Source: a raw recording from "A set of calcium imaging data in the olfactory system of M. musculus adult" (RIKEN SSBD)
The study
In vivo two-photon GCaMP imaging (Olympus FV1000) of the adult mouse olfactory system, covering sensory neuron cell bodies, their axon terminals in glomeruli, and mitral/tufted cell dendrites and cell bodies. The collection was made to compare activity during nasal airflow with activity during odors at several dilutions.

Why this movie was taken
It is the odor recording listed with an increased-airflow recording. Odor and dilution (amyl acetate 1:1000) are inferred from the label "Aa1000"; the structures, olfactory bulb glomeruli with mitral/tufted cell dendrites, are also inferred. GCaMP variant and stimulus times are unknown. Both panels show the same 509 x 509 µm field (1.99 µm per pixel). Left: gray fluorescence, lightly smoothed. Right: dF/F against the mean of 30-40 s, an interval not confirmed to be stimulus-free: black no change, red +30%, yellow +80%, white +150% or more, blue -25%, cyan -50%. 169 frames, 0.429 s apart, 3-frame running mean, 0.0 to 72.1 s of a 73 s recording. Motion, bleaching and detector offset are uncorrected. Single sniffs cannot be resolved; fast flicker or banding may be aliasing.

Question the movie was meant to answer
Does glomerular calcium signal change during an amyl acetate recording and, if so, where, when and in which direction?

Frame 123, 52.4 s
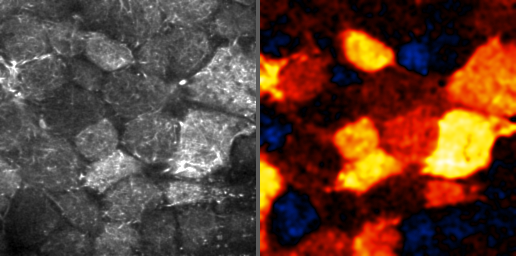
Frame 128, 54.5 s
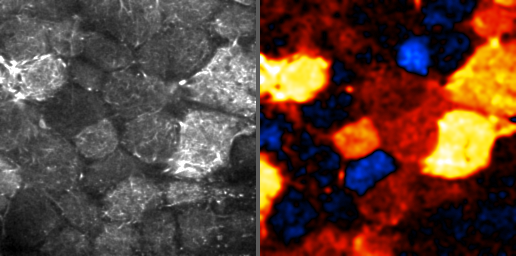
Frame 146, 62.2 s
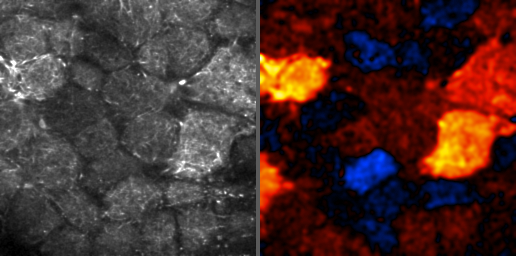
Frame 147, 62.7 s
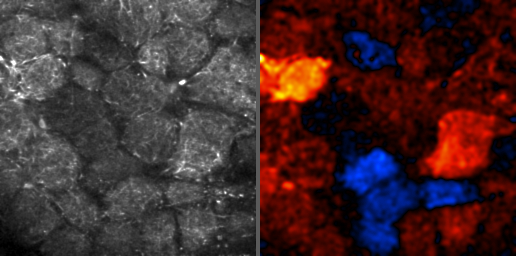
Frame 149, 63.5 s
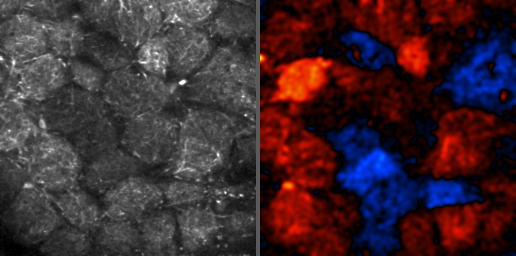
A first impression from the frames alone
Compact active profiles beside a suppressed glomerulus, lasting as long as the suppression. Seen: as the glomerulus above the lower-middle pair falls below reference at 54.5 s, a compact raised spot sits at its left margin. It is present in the 54.5, 55.4, 57.5, 59.7 and 61.8 s frames and is largely gone at 62.7 s. A second compact spot lies farther up, left of the dim central glomerulus, through about 59.7 s. The notes mention neither. Known: juxtaglomerular cell bodies sit in these seams, and many are GABAergic. Inference: these may be somata or processes of interneurons driven by the odor for as long as the adjoining tuft is held down, which would make them candidate sources of the suppression. They could equally be mitral/tufted processes belonging to a neighbouring active glomerulus.

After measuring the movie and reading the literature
Odor-lit specks do not match neighbour's silencing
Tiny bright specks between scent-processing clusters of the mouse brain do light up during an odor, but one copies an excited cluster elsewhere and the other, though it touches a darkened cluster, stops while that cluster is still dark, so this single recording gives no good evidence that they do the silencing.

The tests that would settle the claim cannot be run: there is one odor trial, no cell marker and no manipulation. What can be seen follows.

Seams between olfactory glomeruli hold cell bodies and processes, some inhibitory. The first reader suggested that two small bright spots there might hold down an adjoining glomerulus.

Both spots are real. They stand 17-20 baseline SD above reference, with flat surrounds, and the detector finds none in quiet windows. Drift is too small to produce them. They are in the gray panel, so the dF/F display did not create them. The 3-frame mean and light smoothing could blur onset and size, and a few pixels clip, but averaging would not create them.

Timing does not fit the title. Spot A peaks in the same frame as the glomerulus it touches, when that glomerulus is 131% up. Suppression follows by 54.5 s. A ends with the stimulus near 62.2 s, while the glomerulus stays about 30% down at 65 s and A sits below its own baseline. Spot C is 51 um from suppression.

Their allegiances differ. C, 1 of 2 spots, follows the upper-left excited glomerulus: r=0.95 over both whole recordings once the neuropil it lies on is removed, though only 0.49 if it is not. A remains unassigned. A distant upper-right glomerulus explained 92% of it in the stimulus window, but not its lack of an early response. Without background subtraction A's increments follow its own neighbour, especially in airflow (r=0.92-0.96); with it they do not in odor. Some of that may be neighbour light, but A could belong to the neighbour's circuit.

Airflow offers one comparison. A brightens while its neighbour is excited, scarcely above the surround, and is not an isolated spot. No isolated spot lies near airflow-suppressed regions, 0 of 2. In odor, 2 of 10 spots are within 10 um of suppression and 4 of 10 within 12 um, three of them weak. The second count hints at an excess but uses a detector that favours quiet surrounds.

At 4 x 6 um these look more like processes than somata; that is inference. The nearest opened paper, PMC3578271, already reports ON cells within 20 um of inhibited glomeruli, 8.5% of cases, and leaves their role open. What remains new is two individual time courses. The source paper was not found. The suppression-source reading is not supported, but for A it is not excluded.

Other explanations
1. A inhibits its neighbour: about 0.10; C does: about 0.01. For: A is 8 um away, active through the in-odor dip, shares the neighbour's onset and missing early response. Against: A is below baseline while the neighbour stays depressed after odor, rises without suppression in airflow, and does not anticorrelate in increments. Not excluded.
2. Mitral/tufted dendrite or process of an excited or mixed glomerulus: about 0.6. For: size, branched look, post-stimulus fall shared with glomeruli. Against: no cell marker.
3. Interneuron or other juxtaglomerular process not causing this dip: about 0.25.
4. Noise, motion or display edge: below 0.03.
5. Out-of-focus light creating the spots: below 0.05; it does contaminate traces, notably C's early signal and A in airflow.
6. Chance adjacency. 2 of 10 odor spots lie within 10 um of suppression (A at 8.0, another at 7.2) against 10% of non-responding pixels, so little excess. Within 12 um it is 4 of 10 against roughly 12% interpolated, which goes against pure chance (about 2% by hand binomial, cutoff chosen afterwards). Three of the four are weak (9-17 gray units, 3-5 SD), and the detector demands a quiet surround, which favours such places. Of 5 suppressed regions, 1 has a strong spot within 12 um.

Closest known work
PMC3578271 (passages opened): nearest. In vivo two-photon imaging of mouse juxtaglomerular cells. Same: odor-activated cells by glomerular borders, inhibited glomeruli, and 8.5% of ON cells within 20 um of INHIBITED glomeruli, with their allegiance left open; no clustering of ON cells around inhibited glomeruli. Differs: dye-loaded somata and 2 s pulses; here smaller profiles, a genetic indicator, and odor and airflow in one field. Left as new: only these individual time courses.
PMC6597857 (passages opened): GAD2 and DAT/TH juxtaglomerular somata with short-latency responses; identified cells, single inhalations.
PMC4219419 (passages opened): glomerular interneurons follow strongly activated glomeruli and may inhibit neighbours; somata, seven odors.
PMC3610170 (passages opened): in Kv3.1-GCaMP2 mice external tufted cells and no GABAergic cells are labeled in the glomerular layer; no seam profiles analysed.

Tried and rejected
Motion and noise rejected. A copying the upper-right glomerulus: held for frames 117-169 only, withdrawn after the full-record test. Claim that A is a repeated isolated spot in airflow: withdrawn, since it hardly exceeds its surround. Anticorrelation of A and neighbour: absent in increments. C as part of the glomerulus it lies on: its early signal is that glomerulus's neuropil; subtracting it leaves -7 early and +58 in odor. Two-glomerulus fits of A: R2 0.931 against 0.918, same limited window.

